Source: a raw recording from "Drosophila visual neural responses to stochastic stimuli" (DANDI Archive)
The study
The authors image neurons of the motion-detection circuit in the optic lobe of living fruit flies during visual stimulation. They manipulate single cell types, mainly through ion channel expression, to ask how input timing affects speed tuning of the direction-selective T4 (light edges) and T5 (dark edges) cells.

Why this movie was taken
It is one of many recordings comparing manipulated flies with genetic controls. In this female, tetanus toxin blocks synaptic output of the amacrine cell CT1, an inhibitory input to T4. T4 and T5 express GCaMP6f, brighter when calcium rises; two-photon excitation 930 nm. Left: fluorescence, fixed contrast. Right: dF/F against each pixel's 25th percentile in the clip, -50.7% (black) to +266.2% (white), dim pixels damped. The 195 frames cover 0 to 59.69 s, about 0.31 s apart, only the first 780 of 12762 raw frames, four averaged per frame, 1 px smoothing. Timing assumes 13 Hz; the series header says 3 Hz. Stimulus content and times are not stored; scale is unknown. Frames appear motion-corrected, so black margins and jumps can occur; two raw frames were moved back. Bleaching is uncorrected. Horizontal stripes or uniform flicker are probably stray stimulus light. Orientation may be rotated or mirrored.

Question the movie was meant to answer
With CT1 output blocked, does calcium in T4 and T5 cells change during the session, and if so where and when?

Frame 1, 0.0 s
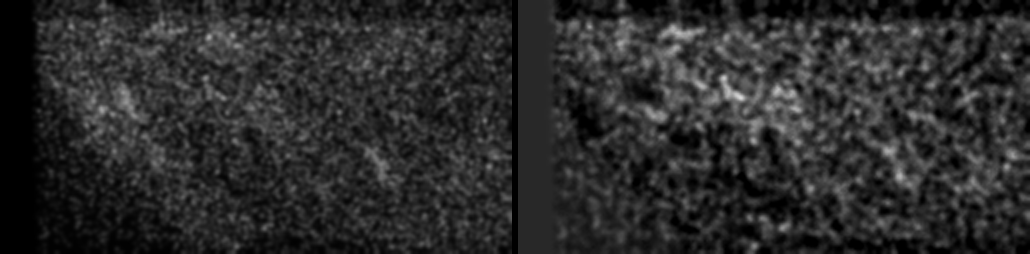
T4 and T5 are the fly's first direction-selective neurons, and this recording uses GCaMP6f to report their calcium. From other work, T4 dendrites in the medulla compare light-edge signals from neighbouring points in the eye, while T5 dendrites in the lobula do so for dark edges. Both send axons to the four lobula plate layers, one per motion direction. Fast excitation reaches T4 at the centre of its dendrite, flanked by inhibition, some of it slower. CT1, a single wide-field amacrine cell whose terminals act almost independently in each column, contacts both T4 and T5 on the side that motion in the non-preferred direction reaches first, and there supplies T4 with GABA [PMC7069908]. Tetanus toxin cleaves synaptobrevin, so CT1 should no longer release transmitter onto either cell type, and the experiment asks whether T4 and T5 still respond and with what timing.

For now the cells look mostly quiet. GCaMP6f fluorescence is low and grainy, with faintly brighter oblique strands that are probably T4/T5 neurites or terminals; the layer cannot be identified. Relative to baseline, dF/F is modestly raised in small patches of one part of the neuropil and low elsewhere. That could be weak local calcium activity, but few photons per pixel would give similar speckle, so one frame cannot establish a response.

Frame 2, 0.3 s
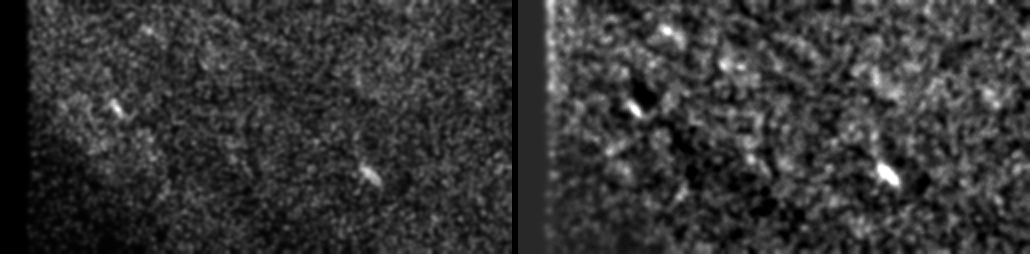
T4 and T5 give no clear sign of a calcium response yet; most of this change is better explained by tissue displacement. Two compact, elongated GCaMP6f-bright structures, probably T4/T5 terminals or neurite segments, now stand out. They lie close to the faint strands seen before, and both have shifted slightly the same way, along with the edge of the imaged area. In dF/F the one nearer the tissue edge has a dark patch right beside it, as expected when a bright structure slides off its usual pixels onto dimmer ones. The earlier strands were therefore probably these structures smeared by movement during averaging.

A real calcium rise in one or both cannot be excluded, since GCaMP6f can brighten within 0.3 s and the second structure is strongly elevated. The surrounding neuropil shows only speckle, with no coordinated rise. If calcium really rose, the signal should persist and decay while the structures stay in place.

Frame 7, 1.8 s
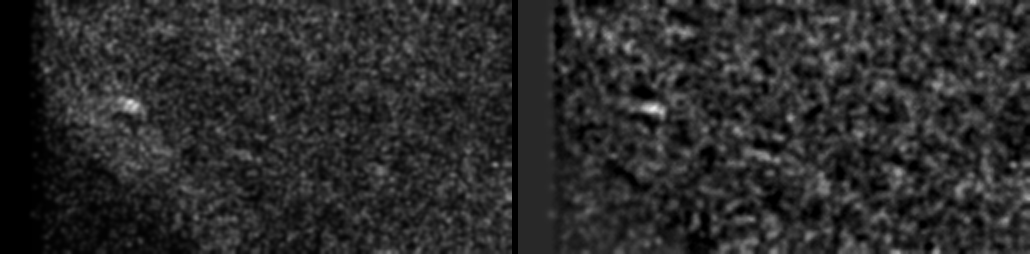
One small T4/T5 process may be letting calcium fall, while the rest of the population shows no coordinated response. The compact structure deeper in the neuropil is strongly elevated at first, then dims stepwise between about 0.9 and 1.5 s while staying nearly in place, leaving only a faint trace now. That is compatible with a calcium transient decaying as GCaMP6f releases calcium, but a slow drift out of the focal plane would look similar.

The structure near the tissue edge behaves differently. It stays bright throughout, so its GCaMP6f signal is probably sustained, and its dark companion in dF/F persists until the last step. Then the tissue jumps sideways, the dark patch shrinks and this structure's dF/F falls, which supports the displacement reading for it. A few weaker spots vanish with that same jump, so their loss cannot be read as calcium decline. Nothing here can yet be attributed to the loss of CT1 inhibition.

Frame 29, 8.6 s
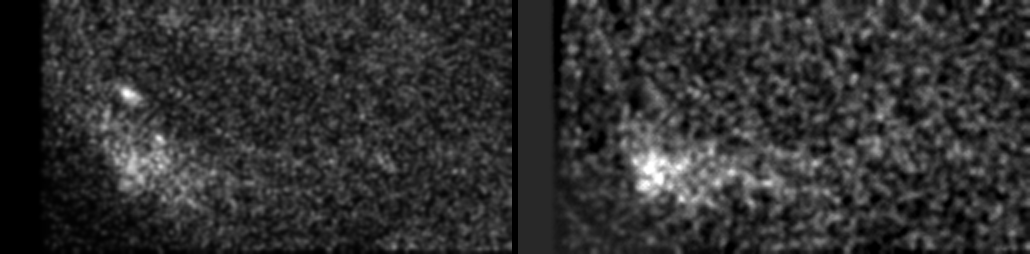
A population of T4/T5 processes now raises its calcium together, the first coordinated response in this recording. The neuropil near the tissue edge stays at baseline up to 8.0 s, shows a first weak spot at 8.3 s, and by 8.6 s GCaMP6f there has brightened strongly, across an area much larger than one terminal, with a weaker band tapering deeper into the tissue. A rise completed within about 0.6 s suggests that many neighbouring neurites were depolarised together, opening voltage-gated calcium channels, perhaps by a moving edge crossing their part of the visual field, though stimulus times are not stored.

The compact bright structure beside this patch stays sharp, nearly in place and without a dF/F rise, so neither a large focus shift nor uniform stray light explains the change easily. Its dF/F had already faded to baseline while it remained bright, further supporting displacement as the cause of its earlier signal.

Blocking CT1 output evidently does not silence these cells, if the block is complete. Whether T4, T5 or both respond, and whether timing is altered, cannot be told here.

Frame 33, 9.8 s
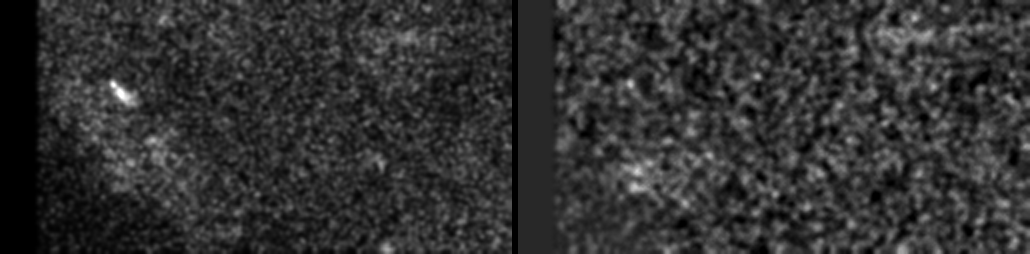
The T4/T5 processes that responded together are now returning to rest, so their calcium rise was a transient that stayed above half its peak for little more than a second. The active patch near the tissue edge stays strong through 9.2 s, shrinks at 9.5 s, and still holds about two-fifths of its peak at 9.8 s, so recovery is under way but unfinished. The weak band extending deeper fades first, while the core lasts longest. Probably the drive has ended or moved on, calcium channels have closed, and pumps and exchangers are clearing calcium as GCaMP6f releases it. The weakly activated processes may simply reach the noise sooner, so this order need not mean a travelling signal.

The compact structure beside the patch becomes sharper and brighter meanwhile, so general dimming cannot explain the decline, though a small focus shift may contribute. A second group far deeper in the neuropil is starting to brighten by 9.5 to 9.8 s, weakly but above its usual fluctuation. The recovery suggests that ending this response does not require CT1 release, if the block is complete; whether it is slowed needs controls.

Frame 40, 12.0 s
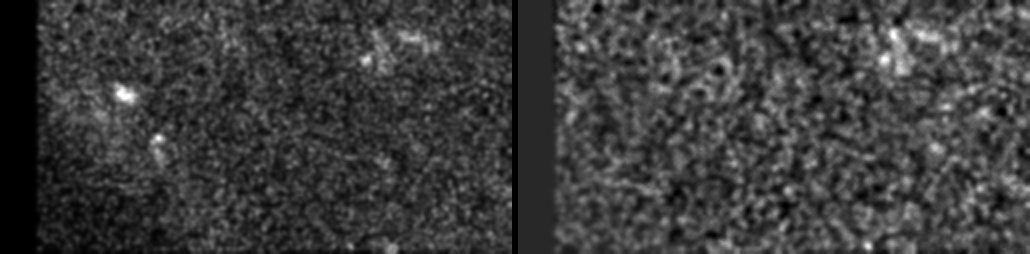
A second, smaller group of T4/T5 processes, deep in the neuropil, probably raises its calcium while the first group finishes recovering. The weak elevation of 9.5 to 9.8 s proves to be its start: a few spots emerge by 10.2 to 10.5 s, the signal blurs during a tissue jump at 11.1 s, and a patchy cluster, roughly twice as strong, is elevated from 11.4 s and still elevated at 12.0 s. The first patch reaches baseline by about 10.5 s, so the two groups are not driven in lockstep. Because T4/T5 projections are retinotopic, the second group may serve another part of the visual field, or another direction layer. Persistence may reflect continuing drive, with calcium entry outpacing clearance.

Over the same seconds the whole field slowly brightens, including the dark area outside the tissue. That is probably stray light from a brightening stimulus, which would mean the first group fired close to the start of a visual event; it also lifts dF/F everywhere without any calcium change.

A focus shift could contribute to the deep signal, since a small process beside the first patch also sharpens without a clear dF/F rise. Whether losing CT1 inhibition prolongs it cannot be judged without exact stimulus times and controls.

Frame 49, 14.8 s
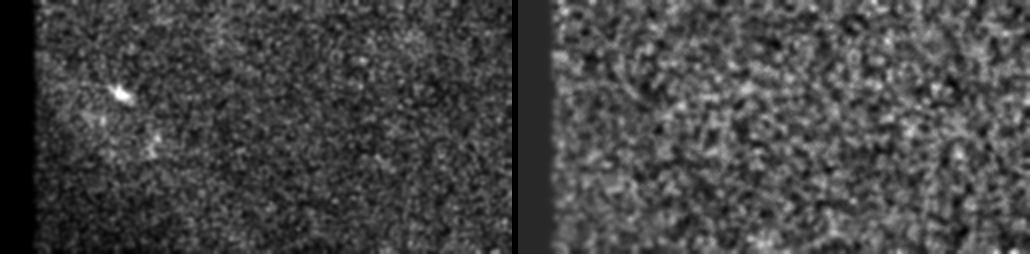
The deep T4/T5 processes lose most of their raised signal by the end of this interval, but the path there weakens the reading of a steadily sustained calcium rise. Their GCaMP6f signal drops by about half at 12.3 s, recovers in the same place by 12.9 s, sharpens by 13.8 s into a thin neurite with bright spots, probably varicosities or terminals, then fades from 14.2 s and is almost gone by 14.8 s. Calcium cycling in these neurites could do this, but such abrupt loss and recovery of the same structure fits small movements in depth at least as well. The small process beside the first patch also turns diffuse at 12.3 s, supporting that, although the compact bright structure stays visible throughout.

So calcium may have been elevated until about 13.8 s and then cleared, but neither its duration nor its decay can be measured here. The first responding group stays at baseline, and no new coordinated response follows, although the stray light that lifts the whole field is still rising and comes close to a plateau by about 14 s.

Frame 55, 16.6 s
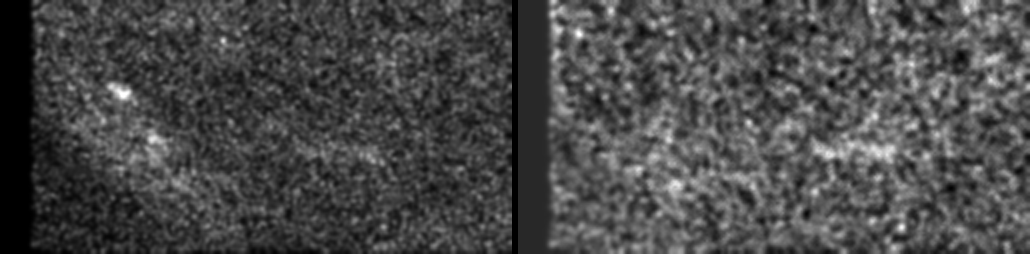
Three T4/T5 groups overlap here. The deep group of the preceding seconds brightens again in the same place, a second deep strand joins it, and the neuropil near the tissue edge begins to rise. The deep group reappears at 15.1 s, peaks at 15.4 s as the same short curved neurite with bright spots, weakens unevenly and reaches the noise only at 16.6 s. The second strand emerges between 15.7 and 16.0 s and stays elevated, more diffusely, at 16.6 s. An edge crossing retinotopically arranged cells could depolarise them in this order, but the groups could also belong to different direction layers.

Movement remains a rival explanation for the deep group, because a neurite that vanishes at 14.8 s and returns at full strength within 0.6 s may simply have left and re-entered the focal plane. Its signal also drops sharply at 15.7 s, just as the compact bright structure changes shape, so its decay is no clean measure of calcium clearance. At 16.6 s the oblique neuropil near the tissue edge exceeds the field-wide light in both GCaMP6f and dF/F while the compact structure dims slightly, which suggests a new calcium rise starting there rather than a focus change alone.

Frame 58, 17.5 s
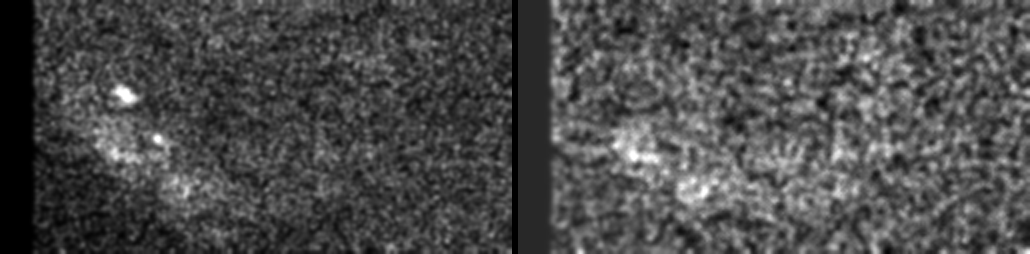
T4/T5 processes in the neuropil near the tissue edge are raising their calcium again, in or close to the region that responded at 8.6 s, while the deep strand fades. The rise that began about 16.6 s is diffuse at 16.9 s and gathers into two separate patches by 17.2 s; both remain at 17.5 s. Neighbouring neurites within each patch are probably depolarised together and admitting calcium. The two patches could be different column groups or direction layers. The field-wide stray light is on a steady plateau, so it neither produces these patches nor marks an obvious change in the stimulus at their onset; a moving pattern of constant mean brightness could still drive them.

The compact bright structure stays sharp and shows no matching dF/F rise. The small process beside it sharpens at 17.5 s, so some movement in depth still contributes.

The deep strand remains elevated at 16.9 s, breaks up at 17.2 s and is only a weak, diffuse remnant by 17.5 s, consistent with calcium clearance or a focus shift. A repeated response suggests the cells remain excitable without CT1 output, if the block is complete.

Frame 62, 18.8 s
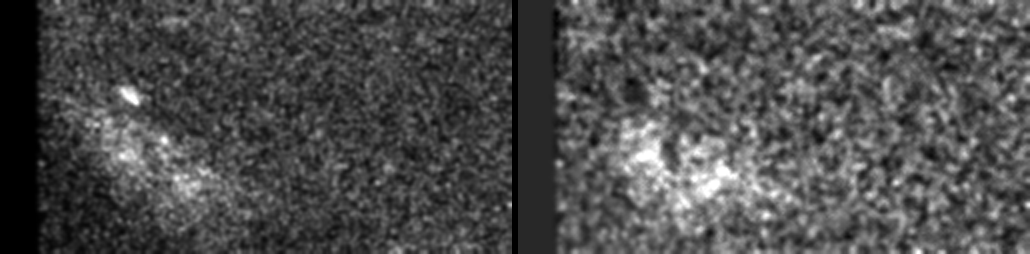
T4/T5 processes near the tissue edge keep their calcium raised and draw in neighbouring neurites, so this second response is longer and broader than the one at 8.6 s. Both patches remain elevated throughout. The deeper one strengthens unevenly to a dense core by 18.5 s, when a short, thin process beside it also stands out. By 18.8 s the elevation is wider and nearly bridges the gap between the patches, though a small sideways tissue shift contributes to that last change.

Depolarisation has probably continued for about two seconds, with calcium entry outpacing clearance, as a longer or repeated stimulus would cause. GCaMP6f's slow decay could also merge brief responses from adjacent columns. The compact bright structure dims at 17.8 s and recovers without a dF/F rise while both patches persist, so focus alone is an unlikely cause.

Loss of CT1 inhibition might prolong or widen such a response, but the first one ended quickly in the same fly, so a different stimulus is an equally good explanation.

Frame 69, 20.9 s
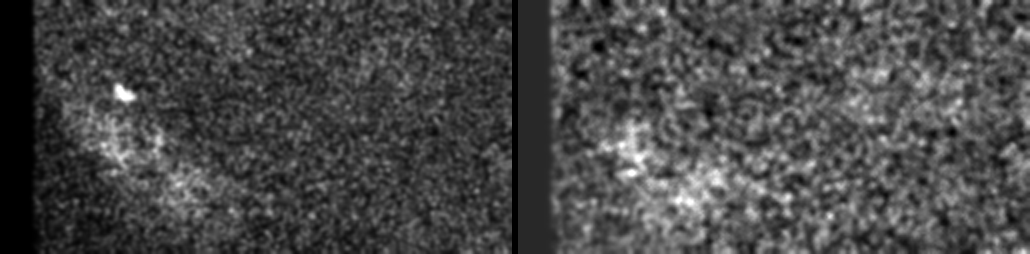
The T4/T5 processes near the tissue edge are only beginning to let their calcium fall, about four seconds after this response began. The deeper group peaks at about 19.4 s, then loses its dense core but still holds roughly three-quarters of its peak at 20.9 s, above the light common to the whole field. The group nearer the edge fluctuates, with a small hot spot at 20.3 s, and has hardly changed since about 19.1 s. Calcium entry is probably still close to clearance in many of these neurites. GCaMP6f usually decays faster than this in neurons, so depolarisation or slow calcium removal probably persists.

Weaker signal joins the two groups until about 20 s and they stand apart by 20.6 s, so the bridging at 18.8 s lasted only a second or two. The compact structure stays bright while changing shape, which argues against general dimming, though movement adds to the unevenness. Distant deep neuropil shows a faint, diffuse elevation from 20.6 s, too weak to call a response. Slow recovery could reflect missing CT1 inhibition, but continuing stimulation would look the same.

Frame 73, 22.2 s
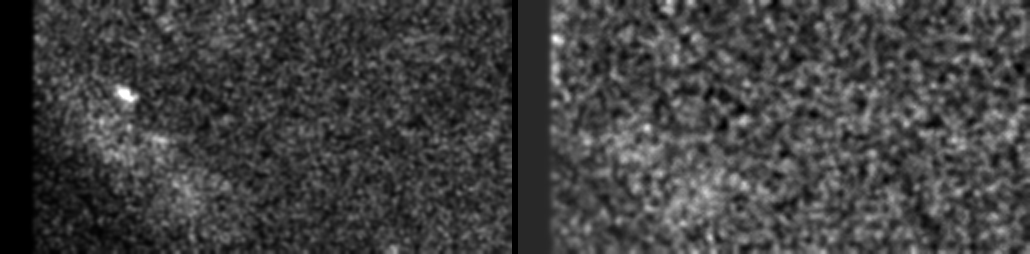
The T4/T5 processes near the tissue edge are now clearly recovering, but they are not yet at rest. The group nearer the edge drops to a little over a third of its peak by 22.2 s, whereas the deeper one keeps about two-thirds of its peak through 21.8 s and about half at 22.2 s. Calcium clearance probably now outpaces entry in most of these neurites, more slowly in the deeper group. A late hot spot there could be a few processes still driven, though its position varies between frames, so noise or movement may contribute.

The field-wide stray light starts to fall from about 21 s, outside the tissue as well, probably because the stimulus is darkening. It makes both patches look weaker in dF/F than they are against their surroundings.

The compact structure dims at 21.2 to 21.5 s but is sharp again by 21.8 s, so a lasting focus loss is an unlikely cause of the decline. Distant deep neuropil is back to speckle, so its faint elevation was not a developing response. These cells begin recovering without CT1 output, if the block is complete, but the slow course needs stimulus times and controls to interpret.

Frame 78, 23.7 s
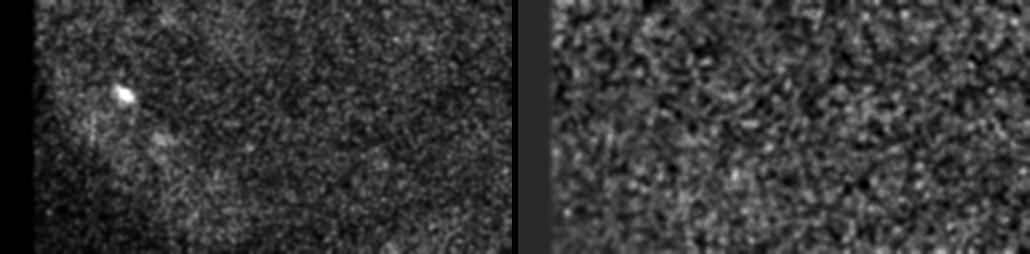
The two groups of T4/T5 processes near the tissue edge part company: the one nearer the edge returns to rest, while the deeper one keeps part of its calcium. At 22.5 s the deeper group is slightly stronger in dF/F than at 22.2 s and the other is still faintly raised. The group nearer the edge is close to baseline by about 23 s, some six seconds after it began to rise. The deeper one weakens through 23.1 and 23.4 s but still stands at more than a quarter of its peak at 23.7 s, as a diffuse patch that frame-to-frame speckle almost hides.

The brief upturn could be a little renewed depolarisation, but it is close to frame-to-frame flicker. The persisting signal probably reflects weak residual drive or slow calcium removal. The stray light common to the whole field has fallen about halfway, so the stimulus is probably darkening, and activity evoked by that darkening, as expected of T5, could contribute; cell type cannot be told here. The compact structure stays bright, and the small process beside the groups sharpens at 23.1 to 23.4 s without a matching dF/F rise, so some movement continues but a general focus loss is unlikely. No other group responds.

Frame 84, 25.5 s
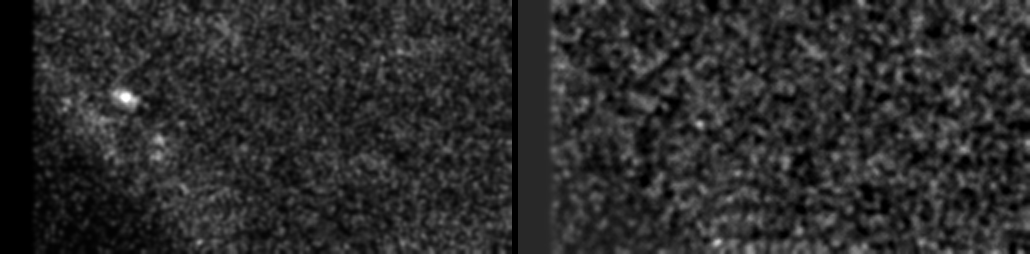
The deeper group of T4/T5 processes near the tissue edge keeps a little calcium throughout, without settling to baseline. It holds steady at about a third of its peak from 24.0 to 24.9 s, with slightly brighter GCaMP6f in the oblique neuropil, drops close to the noise at 25.2 s, and is weakly raised again at 25.5 s. Because the elevation recurs in one place over many frames, it is more than single-frame flicker. A few neurites are probably still weakly depolarised, or calcium removal is slow. The group nearer the edge remains at rest, so this is not a change shared by the whole neuropil.

The stray light common to the field is nearly gone by about 25 s, so the stimulus has probably become dark; subtracting it leaves this patch in place.

Movement in depth is a rival for so small a signal: the compact structure dims at 24.6 s and is sharp again by 25.2 s, while the small process beside the groups repeatedly sharpens and blurs. The dark dF/F streak beside the compact structure at 25.5 s also fits displacement better than a calcium fall. No new coordinated response follows.

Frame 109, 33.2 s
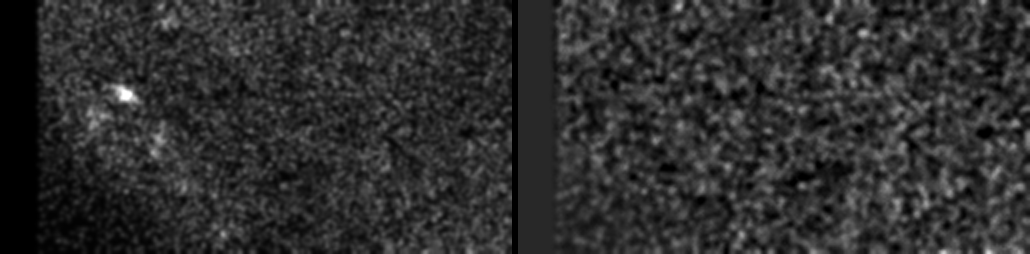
The deeper group of T4/T5 processes near the tissue edge raises its calcium again, weakly but for several seconds. It is still slightly elevated at 25.8 to 26.8 s, climbs by 27.4 to 28.3 s to a diffuse patch of nearly half the earlier peak, and holds a fluctuating level until about 32.6 s. It then falls to baseline within about 0.6 s, by 33.2 s. The group nearer the edge stays at rest. Many neurites are probably mildly depolarised together, and the sharp end suggests that their drive stopped.

The stray light stays at its lowest throughout and begins to rise at about 33 s, just as the patch disappears, so the group is active while the stimulus is probably dark. Activity after darkening would suit T5, and the returning light may end it, but neither is shown.

The compact structure stays bright without a matching dF/F rise, so general brightening is unlikely; a focus change would have to spare it. A small cluster in the most distant deep neuropil is also clearly raised from 25.8 to about 27.4 s, and a faint deep patch appears from 32.3 to 32.9 s; each could be a brief calcium rise or a neurite slipping into focus. The edge signal suggests that these cells remain responsive without CT1 output, if the block is complete.

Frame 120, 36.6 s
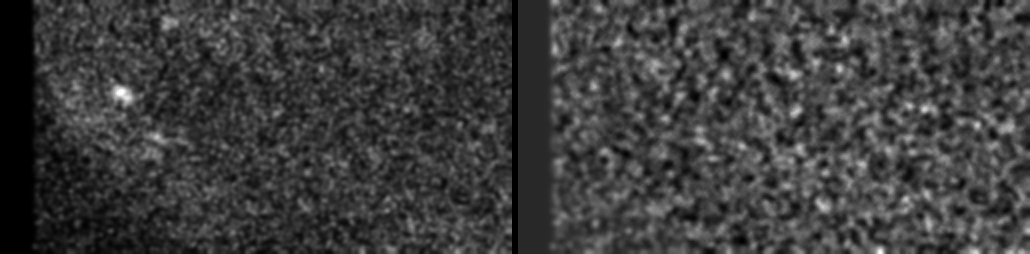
The T4/T5 processes stay at rest, with no group raising its calcium together between 33.2 and 36.6 s. The oblique neuropil near the tissue edge, which responded repeatedly before, shows no patch above its surroundings in any frame, so calcium entry there is probably low and balanced by clearance.

This silence coincides with renewed stray light. From about 33 s dF/F climbs across the whole field and equally outside the tissue, approaching its earlier plateau by 36.6 s, so the climb is not neuronal. The stimulus is probably brightening a second time, as it did from about 9 s, when the edge group fired near the start. In four other flies of this study, two controls and two with CT1 blocked, neuropil responds during this rise, so the absence here is unlikely to be a simple effect of CT1 loss. A different edge direction that these neurites do not prefer, or poor responsiveness in this fly, could explain it.

The compact structure stays bright while changing shape. The small process beside the earlier responding groups sharpens at 34.5 s, blurs, and appears as a short, thin neurite at 36.6 s without a matching dF/F rise, so small movements probably bring different parts into focus. Losing CT1 inhibition, if the block is complete, evidently does not leave these cells continuously active.

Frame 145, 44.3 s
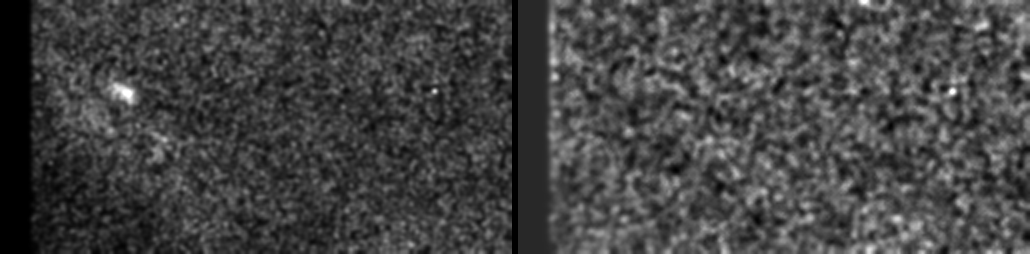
The T4/T5 processes near the tissue edge remain at rest, extending the quiet period to about 11 s. Neither group there regains raised dF/F in any frame, so calcium entry is probably low throughout. The stray light stays on its bright plateau from about 37 s. During the earlier plateau the edge groups responded strongly, so steady brightness alone evidently does not drive them; motion or internal state would have to differ.

One brief exception occurs deep in the neuropil, where the neurite group active from 10 to 16 s is visible again at 44.0 s and gone by 44.3 s. The small process beside the edge groups also sharpens in that frame, so a short movement into focus is likelier than a calcium transient that rises and clears within 0.6 s.

Pinpoint dF/F spots appear beside the compact structure at 39.1 s, and elsewhere at 43.1 and 44.3 s. They are smaller than the neurites and brief, so photon or detector noise is likelier than calcium in single terminals. The small process breaks into spots at 39.1 s and then blurs without a matching dF/F rise, as slight movement in depth would produce.

In other work, T4 also receives GABA from Mi4 and C3 on the same side as CT1 [PMC7069908]. Such remaining inhibition, or simply a lack of effective visual drive, could keep these cells quiet with CT1 blocked.

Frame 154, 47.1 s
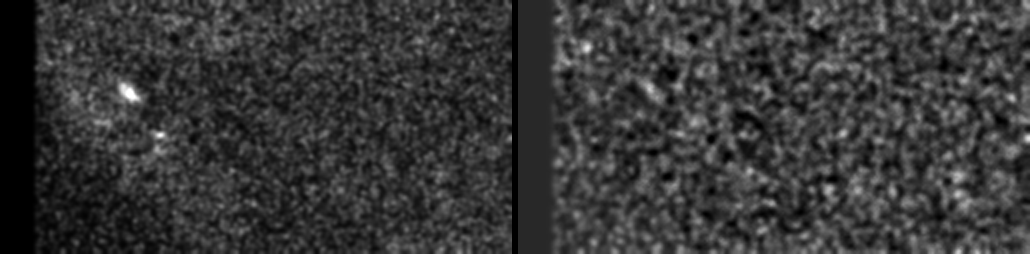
The T4/T5 processes stay at rest, so the quiet period now reaches about 14 s. Neither group near the tissue edge regains a lasting patch of raised dF/F, and the deep neuropil shows only speckle, so most of these neurites probably have little calcium entry. The stray light falls by nearly half over this interval, inside and outside the tissue, so the stimulus is probably darkening again. The edge groups were still raised during the previous darkening but do not respond now, whereas in both control flies of this study neuropil responds at about this time.

The one local change is in the compact structure, where a thin dF/F streak appears at 46.8 s and persists, weaker, at 47.1 s. A small calcium rise is possible, but the structure changes shape and the tissue has shifted sideways by 47.1 s, so displacement explains it at least as well. The small process beside the earlier groups also sharpens, splits, blurs and sharpens again without a matching dF/F rise, as small movements in depth would produce.

A faint pinpoint at 44.9 s, close to the one at 44.3 s, is gone by 45.2 s; noise remains likelier than a terminal's response.

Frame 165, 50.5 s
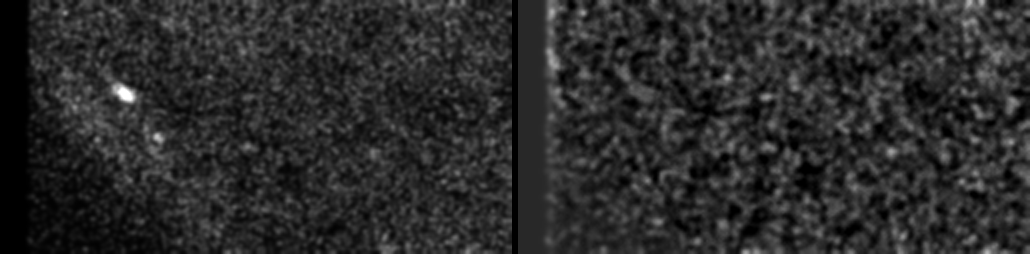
The T4/T5 processes near the tissue edge remain at rest, so the quiet period now reaches about 17 s. Neither group forms a patch of raised dF/F while the stray light falls back to its minimum by about 50 s, so this second darkening ends without a response there. The most distant deep neuropil is faintly and diffusely raised from 49.2 s, close to where a small cluster brightened at 25.8 s. It persists for several frames against falling light, so weak calcium or a neurite near the focal plane is possible, but it is too slight to call a response.

The compact structure and the small process beside the earlier groups dim and blur together at 48.3 s, just after a sideways tissue shift, and both are visible again by 48.6 s. Their shared loss and quick return fit a brief movement in depth better than calcium leaving and re-entering both. The compact structure's dF/F streak is gone by 47.7 s although the structure is still bright, which further favours displacement over a calcium rise there. A pinpoint in deep neuropil at 47.7 s is absent by 48.3 s and is probably noise.

Without CT1 output, if the block is complete, these cells can evidently stay quiet even while the light level changes, though the pattern shown is unknown.

